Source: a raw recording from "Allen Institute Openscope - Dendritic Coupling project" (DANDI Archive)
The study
The authors image layer 2/3 or layer 5 pyramidal neurons in visual cortex of awake, head-fixed mice, at two depths at once, while habituated visual patterns are shown and sometimes violated, to study how activity in distal apical dendrites and in cell bodies is coupled.

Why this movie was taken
It is one of many recordings in the collection, not chosen for its content, and may be uneventful. Female mouse 621602 (Rbp4-Cre;Camk2a-tTA;Ai93, 166 days old), lateromedial visual area. Layer 5 pyramidal neurons express GCaMP6f (brighter when calcium rises with activity). Left panel: nominal depth 9 µm, aimed at apical dendrites. Right panel: nominal depth 335 µm, aimed at cell bodies. A bright cell can ghost at the same spot in the other panel (crosstalk). Gabor sequences run throughout (four 0.3 s images, then 0.3 s blank, every 1.5 s); pattern-violating sequences at 7.9 to 10.6 s and 25.9 to 31.6 s. Mean running speed is listed as 0 throughout. The clip lasts 42.55 s (160 frames); planes were taken at 11.2 Hz, three raw frames averaged per frame, so single images are not well resolved. Motion-corrected and denoised by the authors; fixed contrast set separately per panel, gamma 0.7. Scale not recorded; the picture may be rotated or mirrored.

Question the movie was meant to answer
Does calcium activity in the dendrite and cell-body planes change during the sequences, where and when, and does it differ between regular and pattern-violating ones?

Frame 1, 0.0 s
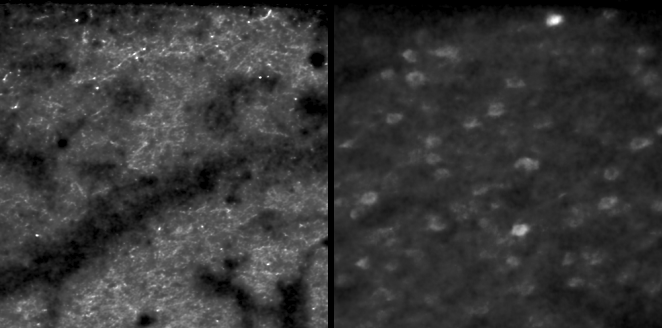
These layer 5 pyramidal neurons span the cortical depth: their cell bodies fire the output spikes, while each apical dendrite climbs to layer 1 and branches into a tuft. In other work, tufts receive much of the feedback from higher areas, whereas basal and perisomatic dendrites receive more local and feedforward drive. Tuft calcium can rise through back-propagating spikes or through local NMDA and calcium spikes, so sampling both depths asks whether the two compartments respond together, and whether a violated sequence changes that.

In the superficial plane, GCaMP6f fills a dense felt of fine processes, probably mostly tuft branches, with a few brighter segments and puncta standing out. Broad dark bands and round gaps are probably pial and penetrating vessels or their shadows, where labelled dendrite is missing or hidden. In the deep plane, scattered somata appear as rings, because the indicator is largely kept out of the nucleus. Most are dim, consistent with low calcium, but two are much brighter and look filled, one near the tissue edge and one in the close-up. They may be active or simply hold more indicator; one frame cannot separate these. This is therefore a baseline during a regular sequence, with the mouse stationary.

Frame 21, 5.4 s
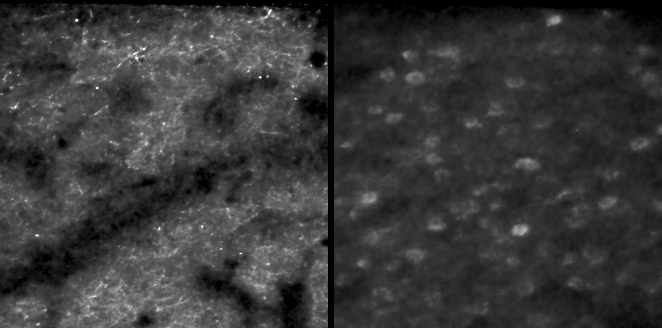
Single layer 5 neurons fire sparsely and independently during these regular sequences, while the population stays near baseline. One far-side soma near the border of the deep plane brightens between 0.8 and 1.1 s, fades, then flares more strongly at 2.4 s and is nearly back down by 3.2 s. That speed fits two calcium transients, probably brief spike bursts, with pumps and buffers clearing the calcium in under a second. Its neighbours do not join in, and two events cannot show locking to the 1.5 s sequence.

The bright soma at the tissue edge declines over the interval, so some of its initial brightness was probably activity. The other bright cell stays nearly constant, favouring high indicator content or sustained activity.

A few dim somata slowly emerge while others fade, and vessel gaps above alter shape, so slight axial tissue movement probably contributes. The tuft shows no transient matching the soma's flares, although its branches may lie outside this plane. Two short tuft pieces do light up alone, one at 4.0 s and one near the long vessel at 4.8 to 5.1 s, each for under about half a second. No soma flares strongly with either, so these are probably brief dendritic events in cells whose bodies are unseen.

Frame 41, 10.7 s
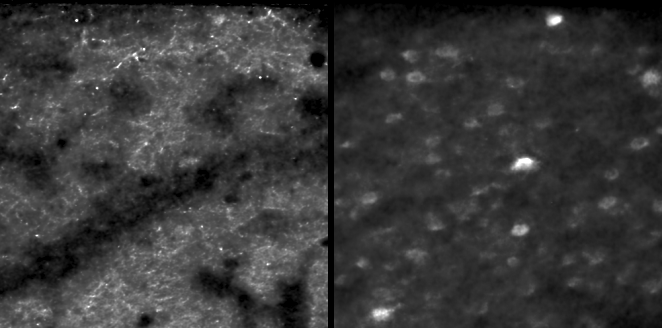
Tuft and cell bodies become active together late in the first violating sequence, and a different set of layer 5 somata fires late in the second, although activity stays sparse. Before the violations begin, the tissue-edge soma flares at 7.0 s as a branched tuft segment and two small pieces near it light up; the tuft fades by 8.0 s. Both repeat together in the violation block, rising at 9.1 s and peaking by 9.6 s. A repeated match makes one cell, with bursts invading its tuft, plausible, but common input to two cells fits too.

A separate pair of tuft segments brightens at 8.8 to 9.4 s, along with a soma in the lower part of the deep plane that had also fired at 6.2 s. Only the 9.1 s rise matches, so their connection is uncertain.

The central soma is steady until 10.2 s but intensely bright at 10.4 s, when a soma on the side opposite the tissue edge flares and a far-edge soma, already rising at 10.2 s, peaks. These jumps probably reflect spike bursts, and no comparable tuft event joins them. The soft round glows above the two brightest somata are probably crosstalk. One block cannot separate a response to surprise from chance clustering.

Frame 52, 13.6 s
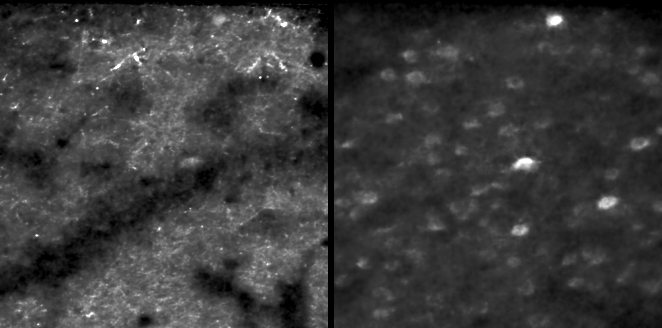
The neurons that fired at the end of the violation block now quiet down, and a partly different set fires once regular sequences have resumed. The soma opposite the tissue edge and the far-edge soma fall back over about 1 to 1.5 s, slower than the first transients, which fits larger bursts or some continued spiking as calcium is cleared. The central soma dims until about 12.0 s, then climbs strongly again by 13.1 s, so it carries activity on top of a steady baseline. A ring-shaped soma peaks at 13.1 s and another flares at 13.6 s, so strong firing does not require a violation.

At 13.6 s the tuft shows its broadest event so far. The branched segment and its two small companions relight as the tissue-edge soma jumps, their third shared event after 7.0 and 9.6 s. A new arched pair of branches and other pieces light up at the same time. They stayed dark in the two earlier events, so they probably belong to a different neuron. In single layer 5 neurons, branches of one tuft are almost always active together (PMC6974354). Shared input could therefore be driving at least two cells at once, though chance is possible. The thin shapes rule out somatic crosstalk.

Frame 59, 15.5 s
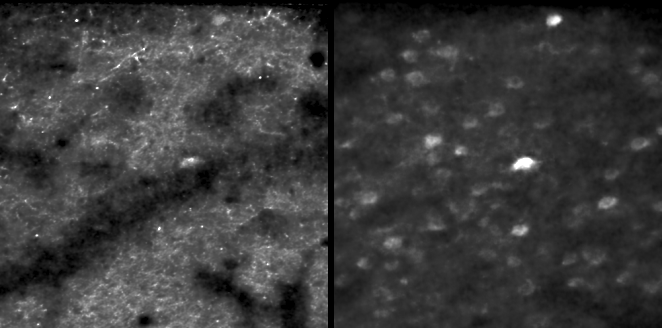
Over this interval the tuft event ends while somatic firing passes to other layer 5 neurons, so the two depths part company. The arched branches stay bright at 13.9 s and are largely gone by 14.5 s, and the branched segment is back near baseline by 14.7 s. Decay within a second fits calcium clearance after a brief burst or dendritic spike, not a sustained plateau. The tissue-edge soma peaks at 13.9 s but stays bright through the interval. If it owns the branched segment, its thin branches clear calcium faster than the body, or the body keeps spiking.

The central soma declines until 14.5 s, then flares abruptly at 14.7 s and stays bright. The arched branches do not relight with it, so they probably belong to another cell, or this burst failed to invade them; the glow above this soma follows it, as crosstalk would.

The soma that flared at 13.6 s rises again at 14.7 s. Three more join one after another: one at 14.7 to 15.0 s, a small one by 15.3 s, another at 15.5 s. This staggered recruitment, during regular sequences, suggests loosely clustered firing without a single synchronous volley.

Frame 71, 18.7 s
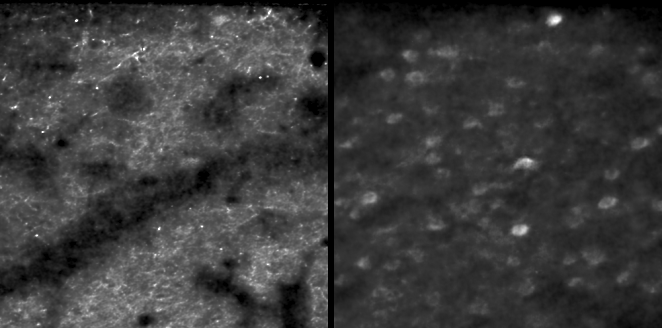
Layer 5 firing passes through a few more brief bursts and then subsides, with regular sequences still running. One neighbour of the central soma peaks at 15.8 to 16.1 s and fades over the next one to two seconds, while a ring-shaped soma flares at 15.8 s and is dim by 16.6 s. The central soma falls quickly to 17.1 s, then levels off, as expected once bursting stops and calcium clears; its tuft-plane glow fades with it, supporting crosstalk.

At 16.6 s the branched tuft segment and a nearby short piece light up as the tissue-edge soma flares, and the tuft is mostly dark again by 17.1 s. This is their fourth shared event, after 7.0, 9.6 and 13.6 s, so a common cell whose bursts invade its tuft becomes the likelier reading, though shared drive to two cells remains possible. A far-side soma also brightens at 16.6 to 16.9 s, but it was silent in the earlier events. A deep-plane point directly beneath the segment is probably crosstalk, not its trunk.

From 17.7 to 18.7 s both depths are mostly quiet despite continuing stimulation, with the tissue-edge soma still clearing calcium. These images therefore do not reliably drive most of these cells.

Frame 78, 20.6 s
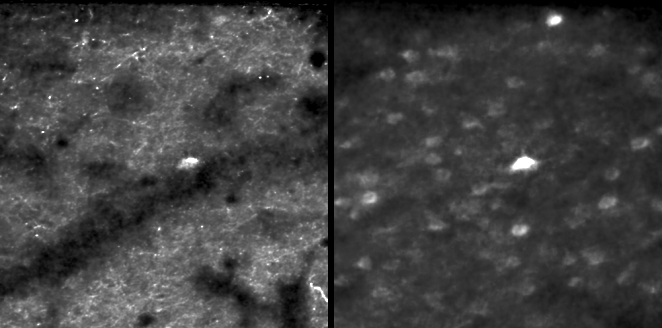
Two layer 5 neurons burst in turn during regular sequences, ending the lull. At 19.3 s the tissue-edge soma flares as the branched tuft segment brightens weakly; the tuft fades by 19.8 s, while the soma stays bright and clears over the following seconds. This is their fifth shared event, and every flare of this soma since 7.0 s has come with the segment. A common cell is therefore likely, although common input to separate cells could do the same.

The central soma jumps by 19.8 s and stays intense to 20.6 s, long enough to suggest repeated bursting. Its short proximal processes now stand out, probably because calcium rises in them too. Its tuft-plane glow dips at 20.3 s and recovers at 20.6 s, perhaps marking a second burst that the saturated soma hides.

At 20.6 s a previously dark tuft branch lights up at the far edge, and so does a short tuft segment near the opposite border. A lateral soma and its neighbour brighten in the same frame, as does the diffuse background in the deep plane. No bright soma lies beneath the far-edge branch, so this is genuine dendritic calcium from an unidentified parent cell.

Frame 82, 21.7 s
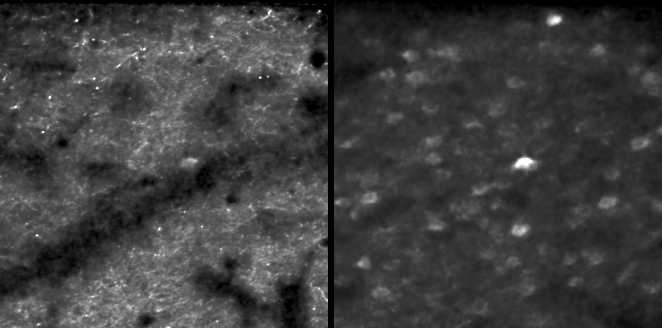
A small burst of layer 5 activity ends here, with tuft and somatic calcium both falling back during regular sequences. The far-edge tuft branch stays bright through 21.1 s, dims by 21.4 s and is only a faint thread at 21.7 s. Calcium was therefore high along the visible branch for over half a second, probably from a dendritic spike or a back-propagating burst, and was then cleared quickly. The tuft around it stays unchanged, so the event is not shared across the felt. A short segment near the opposite border, lit since 20.6 s, peaks at 20.9 s and is dark by 21.1 s, sooner than the far-edge branch.

Two previously dim somata, a ring-shaped one and one on the far side, flare only by 20.9 s and fade by 21.7 s. They brighten after the branch was already lit, so their somatic bursts are unlikely to have started its signal, though the 0.27 s averaging limits this argument. The lateral soma and its neighbour do fit in time: they rose with the branch, peak at 20.9 s and fade alongside it. They lie across the field from it, so shared drive is at least as likely as a common cell.

The central soma's tuft-plane glow falls sharply by 21.4 to 21.7 s, implying that its prolonged bursting has stopped; its near-saturated body dims visibly only at the end.

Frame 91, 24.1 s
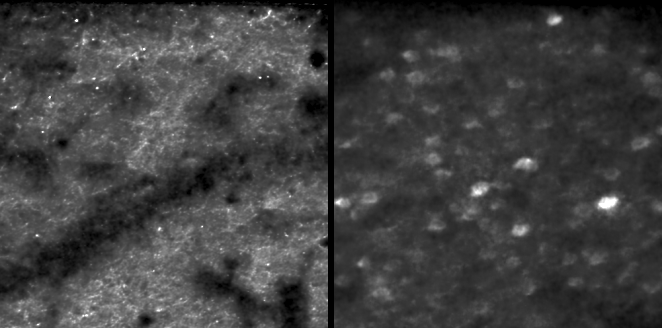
Layer 5 activity lapses for about two seconds, then several neurons fire almost together while the sequences are still regular. The central soma fades gradually through 23.5 s, and its dimmer rounded side, probably the nucleus, becomes visible. This tail is slower than its earlier drops, consistent with clearing a large calcium load after prolonged bursting, perhaps with some residual spiking. Meanwhile, one soma far from it brightens by 23.0 s and has largely faded by 23.5 s, a brief isolated burst.

Between 23.5 and 24.1 s, three well-separated somata flare: one beside a short process near the central cell, one at the lateral edge, and the brightest on the opposite side of the plane. Shared input is possible, but so is chance, and the short process does not brighten. The next violation starts at 25.9 s, so surprise cannot explain this clustering.

The far-edge tuft thread fades, and no branch clearly joins the somatic flares. The soft patch above the brightest soma is probably crosstalk. These cells' tufts may lie elsewhere, or their bursts may not have reached the sampled branches.

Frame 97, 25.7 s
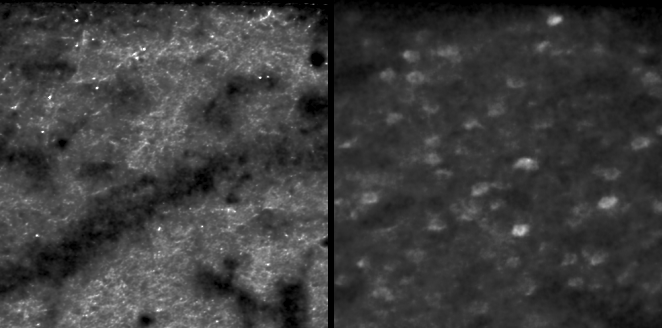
The clustered layer 5 burst winds down here, with each cell clearing calcium on its own course, so shared onset did not lead to sustained joint firing. The soma at the lateral edge fades first. The one beside the short process declines steadily and is dim by about 25.2 s, as expected if spiking stopped soon after the flare. The brightest soma falls quickly to 24.9 s, rises again at 25.2 s and then declines, which fits a few extra spikes during recovery. The bright cell below the crescent-shaped soma also steps up at 25.2 s and a few dim somata lift slightly, so that second rise may be weakly shared. The crescent-shaped soma, the central cell of the earlier bursts, keeps slowly clearing calcium.

The tuft remains mostly at baseline. A small spot near the tissue edge brightens at 24.4 to 24.6 s without a matching soma. By 25.7 s a short segment just beyond the long vessel stands out, perhaps the start of a local dendritic event, though one frame cannot establish this. The violations start at 25.9 s, so this mostly quiet state is the baseline for comparison.

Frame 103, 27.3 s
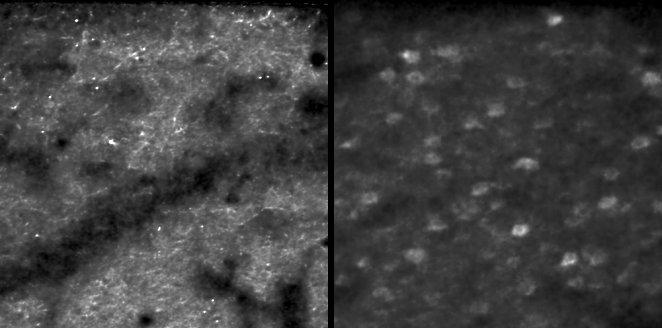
Layer 5 cells stay quiet through most of the first violating sequence of this block, then several somata and tuft branches become active together near its end. The short segment beyond the long vessel stays bright at 26.0 s and fades by 26.5 s; because it lit before the violations began, this brief dendritic event was not caused by them.

A far-edge soma, the one that peaked at 10.4 s in the first violation block, rises by 27.0 s. By 27.3 s two somata in the lower part of the deep plane and one nearer the tissue edge have brightened, probably from spike bursts. In the tuft, separate short pieces above the long vessel light up almost at once, only faintly hinted at before. No bright somata lie at matching spots, so this is probably genuine dendritic calcium, perhaps from one cell's back-propagating burst or shared tuft input. The brightest piece also lit alone at 4.8 s, in a regular sequence.

The timing would suit a response to the violation, and tuft and somata also fired together late in a violating sequence at 9.1 to 9.6 s. A broader joint event occurred at 13.6 s during regular sequences, however, so surprise is not required.

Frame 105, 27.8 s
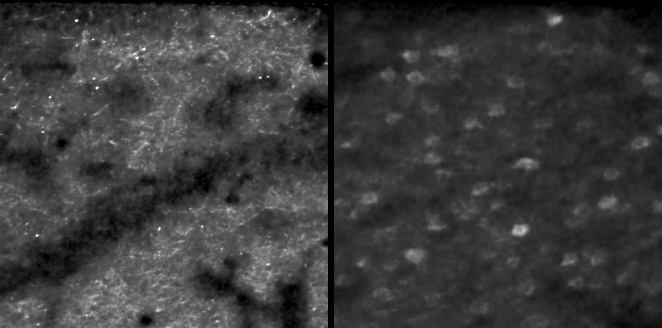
The joint tuft and soma event is ending, and calcium clears within about half a second even though the violation block continues. By 27.6 s most of the tuft pieces above the long vessel have nearly faded, while the brightest one outlasts them and is only a faint thread by 27.8 s. Their near-common onset and rapid fall fit one brief back-propagating burst or synchronous dendritic spiking rather than a sustained plateau. The brightest piece may simply have started with a larger calcium load.

Below, one of the lower somata is still bright at 27.6 s and then drops sharply, its neighbour fading with it, while the soma nearer the tissue edge and the far-edge soma also dim. The other lower soma peaks later, at 27.6 s, and is only starting to fall at 27.8 s, so its firing probably continued or began later. Thus the tuft event had no lasting effect on nearby tuft or on the population, and by the 1.5 s timing the second violating sequence is now starting without an obvious joint response.

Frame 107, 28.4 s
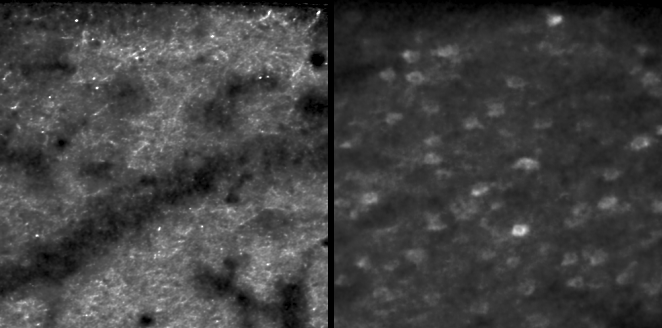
Layer 5 activity stays sparse in the second violating sequence: one somatic burst ends as another cell and a new patch of tuft become active. The lower soma that outlasted its neighbours fades steadily from 27.8 s and is nearly at baseline by 28.4 s, so its spiking had probably stopped by about 27.8 s and calcium was then cleared. At 28.4 s a soma between the crescent-shaped cell and the bright cell below it brightens, mostly on one side of its ring, which suggests a modest burst. Most other somata barely change.

In the tuft, two thin segments near the far edge light up between 28.1 and 28.4 s. Neither has a bright soma beneath it, so this is probably genuine dendritic calcium, either two pieces of one cell's tuft or separate branches driven together. They differ from those active at 27.3 s, and those do not relight, so the second violating sequence has not repeated the earlier tuft response. The new soma's timing matches, but that does not show a shared cell.

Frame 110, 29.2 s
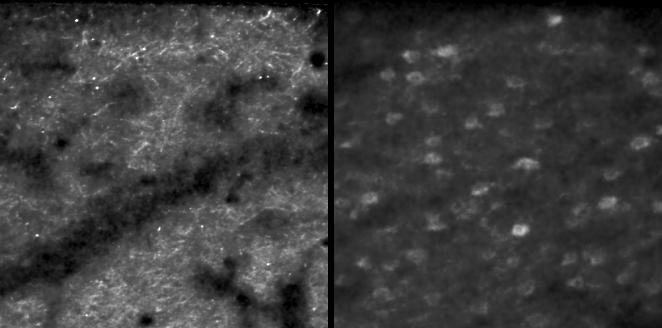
Layer 5 cells mostly rest as the second violating sequence gives way to the third (from about 28.9 s by the 1.5 s timing), with one modest burst fading and another cell gaining calcium. The soma between the crescent-shaped cell and the bright cell below it holds through 28.6 s and then declines to a dim ring by 29.2 s, so its spiking was probably brief. One soma of the medium-bright edge cluster, opposite the far edge, brightens over about half a second from 28.9 s while its close neighbours stay steady. That modest, single-cell rise suggests a few added spikes, not a strong burst or shared drive, although slight axial movement could contribute.

In the tuft, the two far-edge segments part ways. The one beside the round vessel gap fades from 28.6 s and is at baseline by 29.2 s, as calcium clearance predicts. The other dips at 28.6 s and brightens again at 28.9 s before weakening, so it probably received a second brief event of its own, and the two need not belong to one cell. No widespread tuft or somatic response has marked the start of the third sequence so far.

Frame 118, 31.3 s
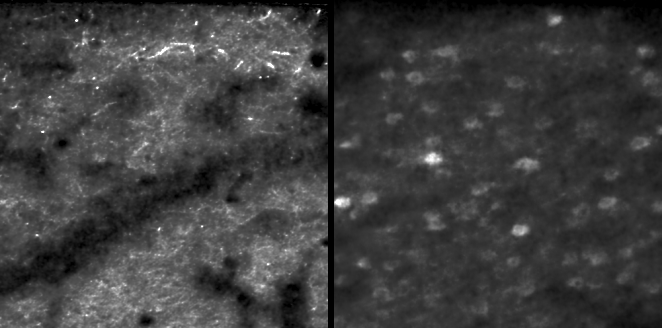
Layer 5 activity stays low through the third violating sequence, then cell bodies and tuft fire close together late in the fourth. The edge-cluster soma that had been gaining calcium fades by 30.0 s. A soma in the lower part of the deep plane brightens at 30.5 s, peaks at 30.8 s and falls by 31.0 s, a brief burst. By 31.0 s two others, one at the lateral edge and one farther in, flare, and the edge cell climbs further by 31.3 s, suggesting continued spiking.

Only at 31.3 s does the tuft light up: a long arched branch and several separate segments strung toward the far edge, with a far-side soma brightening alongside. Back-propagation takes milliseconds, so the first bursts of the two earlier somata probably did not trigger this; a later burst, another cell or local dendritic spikes could have.

Tuft calcium has now risen late in the first, second and fourth sequences of this block, near 27.3, 28.4 and 31.3 s, but weakly in the first two and in different branches each time. The third sequence lacked such an event, so any violation response is inconsistent.

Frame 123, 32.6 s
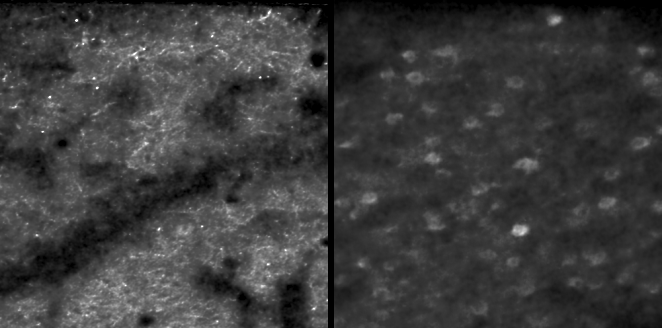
Tuft calcium peaks just as the violation block ends and is then cleared quickly, while the somata that fired earlier are already recovering. The arched branch and separate segments brighten slightly further at 31.6 s, along with a short spindle-like segment between the vessel gaps. They fall together by 31.8 s, leaving faint threads by 32.1 s. This shared time course supports one cell's tuft or synchronously driven branches, in a brief event rather than a sustained plateau.

The lateral-edge soma and the one farther in drop while the tuft is still at its peak, which weakens them as its source. The far-side soma fits better: it flares at 31.6 s, stays bright at 31.8 s and fades by 32.4 s, and it lies near one end of the string of segments. It is, however, the cell that flared about as strongly at 2.4 s, when none of these branches brightened. If it owns them, that earlier burst failed to invade the tuft. In other work, calcium transients do become rarer from soma to tuft (PMC6974354), but this match may equally be chance or shared input.

Regular sequences have resumed, and neither depth shows a new joint response by 32.6 s.

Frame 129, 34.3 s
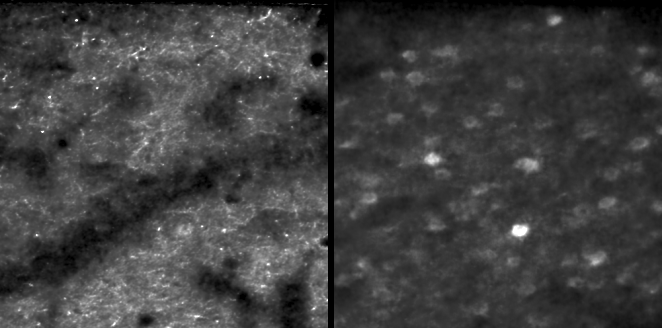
Layer 5 activity stays near baseline for most of the first 1.5 s, then several cell bodies fire together while regular sequences run. The main early exception is a far-edge soma that brightens modestly around 33.5 to 33.7 s and fades by 34.3 s, probably a few spikes. Between 34.0 and 34.3 s the bright cell below the crescent-shaped one flares intensely, while two well-separated cells, one on either side of it, also jump. These rises probably reflect near-synchronous bursts, through shared input or coincidence. The crescent-shaped cell changes little, so the drive is not general.

In the tuft, no long branch lights up, but two separate short pieces are clearly brighter at 34.3 s and others are beginning to rise. They lie away from the bright somata, so they probably carry dendritic calcium from back-propagating bursts or shared input.

By the 1.5 s timing this falls late in a regular sequence, as the 27.3 and 31.3 s events did in violating ones, so late, clustered firing is not specific to violations.

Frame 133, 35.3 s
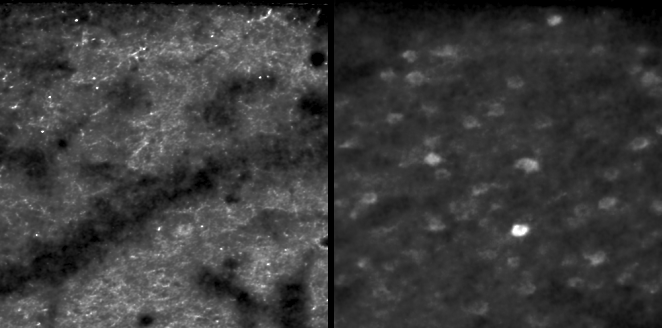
The clustered layer 5 burst peaks with a brief, scattered tuft event, and both compartments then clear calcium. At 34.5 s the three co-active somata are at their brightest, while separate short segments and puncta light up across the tuft, on both sides of the long vessel. Most have no bright soma at the matching spot, which favours genuine dendritic calcium; the soft glows above the two brightest cells are probably crosstalk. Pieces so widely scattered could come from several tufts driven together.

The tuft largely fades by 34.8 s, while the somata take longer. The bright cell below the crescent-shaped one stays intense through 34.8 s, then shows its dimmer centre, as expected once spiking stops but a large calcium load remains. Back-propagating bursts or shared input could link the depths.

This joint event occurred during a regular sequence and is as broad as the one at 31.3 to 31.6 s, weakening any violation-specific reading. The next sequence, from about 34.9 s, brings no new response by 35.3 s.

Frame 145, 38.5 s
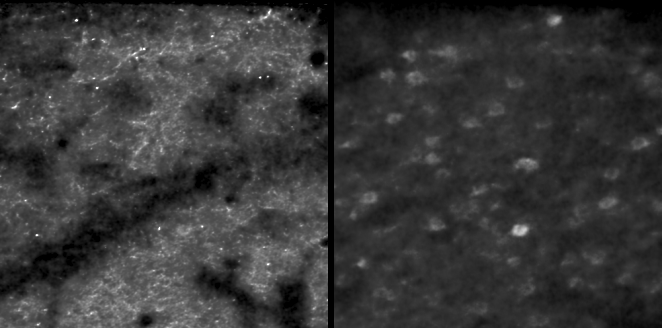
Layer 5 neurons spend about three seconds mostly clearing calcium, and the regular sequences beginning near 36.4 and 37.9 s evoke no clear joint response. The bright cell below the crescent-shaped one dims almost continuously, its darker centre, probably the nucleus, still visible. This tail outlasts a brief GCaMP6f transient, suggesting a large calcium load, perhaps with residual spiking. A co-active soma on one side of it also falls steadily toward baseline.

A thin process in the deep plane, faint at 35.3 s, lights up at 35.9 s, fades by 36.4 s and is nearly gone afterward. It is probably a dendrite crossing this depth, carrying a local or back-propagating signal; no nearby soma flares with it, so its parent is unknown.

In the tuft, two small spots near one edge brighten together at 36.7 s and fade by 37.5 s, probably a brief dendritic event without a visible somatic partner. The branched segment looks like a longer thread by 38.5 s, but its brightness does not rise and vessel gaps change with it, so slight axial movement explains this better than activity.

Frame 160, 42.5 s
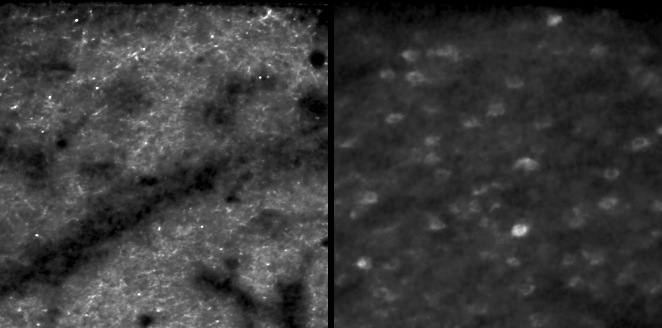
Layer 5 neurons end the recording with three separate somatic bursts and no clear joint tuft response, all during regular sequences. The crescent-shaped cell flares at 39.1 s and is nearly back down by 39.9 s, as expected of a brief spike burst followed by calcium clearance. A dim soma between it and the tissue edge is raised at 41.2 to 41.7 s and fades by 42.5 s, when a small soma on the opposite side of the plane flares and the bright cell below the crescent-shaped one rises a little. Their mostly staggered timing suggests independent firing.

The branched tuft segment shows no transient through this interval, and the tissue-edge soma that fired with it before also stays quiet.

Across the clip, joint tuft and soma events occurred near 7.0, 13.6, 16.6, 20.6 and 34.5 s in regular sequences and near 9.4, 27.3 and 31.3 s in violating ones, with a weaker one near 28.4 s. Coupling is therefore plausible. Violating sequences do not have a response of their own that repeats each time.

